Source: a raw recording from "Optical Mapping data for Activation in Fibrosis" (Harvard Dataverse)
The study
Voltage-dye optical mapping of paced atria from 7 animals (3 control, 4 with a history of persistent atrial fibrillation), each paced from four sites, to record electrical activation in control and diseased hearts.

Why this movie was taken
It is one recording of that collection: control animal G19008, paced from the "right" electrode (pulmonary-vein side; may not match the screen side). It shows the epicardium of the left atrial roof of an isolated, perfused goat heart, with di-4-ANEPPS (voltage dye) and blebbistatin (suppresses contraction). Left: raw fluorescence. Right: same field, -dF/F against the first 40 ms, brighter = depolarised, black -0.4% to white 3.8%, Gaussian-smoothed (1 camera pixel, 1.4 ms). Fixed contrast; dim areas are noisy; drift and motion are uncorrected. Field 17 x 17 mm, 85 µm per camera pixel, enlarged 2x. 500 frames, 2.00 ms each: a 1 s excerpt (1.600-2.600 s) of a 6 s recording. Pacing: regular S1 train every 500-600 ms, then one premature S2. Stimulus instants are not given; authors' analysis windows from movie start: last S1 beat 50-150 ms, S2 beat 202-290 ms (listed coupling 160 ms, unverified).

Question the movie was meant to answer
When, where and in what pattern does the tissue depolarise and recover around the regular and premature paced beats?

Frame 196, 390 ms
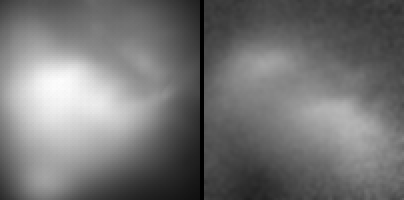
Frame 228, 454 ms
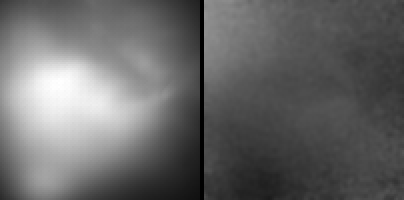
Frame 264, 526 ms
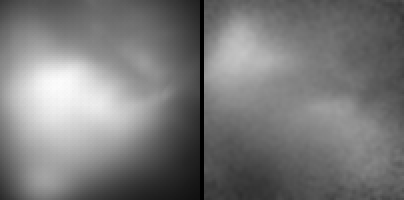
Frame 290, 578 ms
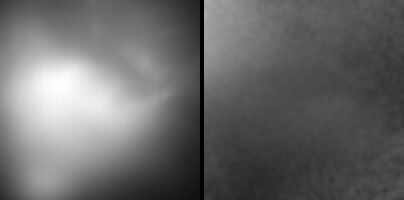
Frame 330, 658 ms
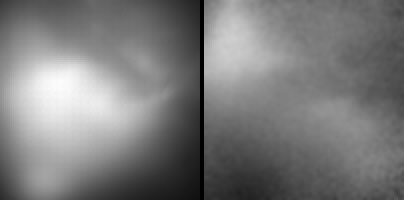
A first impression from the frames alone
Crossing time does not follow preceding rest: the sixth wave is slower than the third despite more rest. Seen (notes): local intervals before waves 2-6 were 138, 142, 118, 126 and 157 ms, and crossing times were 25, 19, 32, 33 and 27 ms. Subtracting the preceding half-height duration gives rough rests of 72, 82, 59, 70 and 100 ms. The sixth wave has the longest rest yet needs 27 ms, against 19 ms for the third. The fifth needs 33 ms, against 25 ms for the second at similar rest. Established: if rest alone set conduction velocity, longer rest should give equal or faster conduction. Inference: conduction may carry memory from the short-cycle beats, such as slow sodium-channel recovery or accumulated ionic change. Alternatively, wave 3 may look fast because it entered from depth over a broad area. This qualifies my note that longer rest simply restored speed.

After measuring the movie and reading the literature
Rest alone does not set wave crossing time
In one control goat atrium, a wave that followed a shorter rest crossed the view faster than a later wave with more rest, and it also beat a fully rested wave over most of the field, so a slowing memory of earlier beats cannot be the whole story; the cause, perhaps a hidden difference in how the wave arrived, was not shown.

After the regular beat this control atrium shows six further waves in the excerpt. The reader's comparison is real: wave 3, after about 80 ms of rest, crosses 14.5 mm in 18.1 ms, while wave 6, after about 99 ms, takes 25.6 ms. The raw fluorescence gives 18.1 and 25.5 ms, so the dF/F display did not create it; noise is 0.1-0.3 ms and end-point ranges do not overlap. Smoothing (1 pixel, 1.4 ms) is small beside 7.5 ms. What projection can do is different: the camera averages through the wall, so an oblique front can look fast. The one-second excerpt leaves one beat per rest value.

The difference sits mainly in the middle of the route: 5.9 v 12.3 ms, against 4.6 v 5.2 before and 7.7 v 8.2 after. Away from the entry, wave 3 is faster in 86% of 4767 pixels, and in 88% of 2076 pixels where headings match within 10 degrees. Across waves 1-7, speed follows rest poorly: median Spearman 0.25, with 10% of 281 sampled pixels at 0.8 or above. The reader is right that rest alone does not set speed here.

Memory is another matter. Wave 3 is faster than rested wave 1 in 78% of 2492 heading-matched pixels, though in only two of four zone medians. A memory that slows beats cannot give that excess. Two observations still leave room for some history effect: wave 6 is no faster than wave 2 despite 20 ms more rest, and wave 4 beats wave 5 in 92% of 3297 heading-matched pixels at nearly equal rest.

I favour a difference in how wave 3's front reached the tissue, at 0.55, as an inference. Wave 7 shows that entry can matter: with similar rest to wave 6 but another entry, it crosses in 12.8 ms. For wave 3 the direct tests do not confirm it. Heading does not explain the gap, band curvature is more convex (0.212 v 0.117 per mm), and band upstroke shape is the same (0.48 v 0.50). Upstroke shape does differ left and top. No second early island was seen.

G19003, the only other testable movie of five opened, is weakly consistent: 2 of 69 overlapping legs are perfectly ordered by rest, median rho -0.6. I withdraw my earlier claim that it shows strict ordering.

PMC8496790, the nearest paper opened, studies only the last S1 and S2 and discusses direction. What remains is a described single run, not a mechanism.

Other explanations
1. Slowing memory from short cycles: 0.12 as main cause of the 3/6 difference. For: wave 6 no faster than wave 2 with 20 ms more rest (heading-matched 1.01; faster in 53% of 2746 pixels); wave 4 faster than wave 5 in 92% of 3297 heading-matched pixels at 1 ms rest difference, ratio 1.30. Wave 6 slower than rested wave 1 in 90% of heading-matched pixels (0.87), but plain restitution predicts that too. Against: wave 3 exceeds wave 1; first and last legs nearly agree.
2. Supernormal conduction in wave 3: 0.08. Would explain wave 3 above wave 1. Against: wave 2 at 3 ms less rest is slower in 76% of heading-matched pixels.
3. Timing or display artefact: 0.02. Raw panel, three thresholds and dV/dt agree on the total.
4. Heading and anisotropy alone: included in geometry, about 0.05; heading matching leaves the difference.
5. Entry latency: waves 4 and 5 lose 14.0 and 8.8 ms before A, but waves 3 and 6 do not differ there.
6. Unknown: 0.23.

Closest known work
Nearest opened: PMC8496790, same preparation; discusses direction and prematurity as influences on conduction. Left as new: a description of one run of waves in which crossing and local speed do not follow rest.
PMC7074567 (opened, passages): human atrial extrasystoles, endo-epicardial asynchrony, direction effects. Differs: electrodes on both faces, single beats.
PMC4400155 (opened, passages): rabbit ventricle; optical upstroke mixes transmural and lateral components. Differs: ventricle, near-infrared dye.
PMC5010207 (opened, passages): human ventricular activation and repolarisation restitution interact; cites work on conduction restitution and short-term memory. Differs: S1-S2, ventricular.
PMC6215968 and PMC11122149 (not opened, abstract openings only): thickness, curvature, rate and wavefront direction as influences on conduction velocity.

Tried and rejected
- My first draft said rest regains its role in the upper left (rho 0.94) and in G19003. Both were selected: the upper left dropped wave 7 after the fact (with it rho 0.82), field-wide rho is 0.25, and only 2 of 69 G19003 legs are perfectly ordered. Withdrawn.
- It also called wave 3 the single outlier. In the band wave 4 (0.67 m/s) also exceeds wave 1 (0.49), and dropping waves 3 and 7 leaves rho -0.50 there. Withdrawn.
- dV/dt maps jump between double upstrokes, so 50% crossing was used. Fits at the entry reach 9.8 m/s and were excluded.
- Lower-left early spot as second entry: faint, in other waves too.
- G19004: event matching unreliable. A check stopped at its APD table.

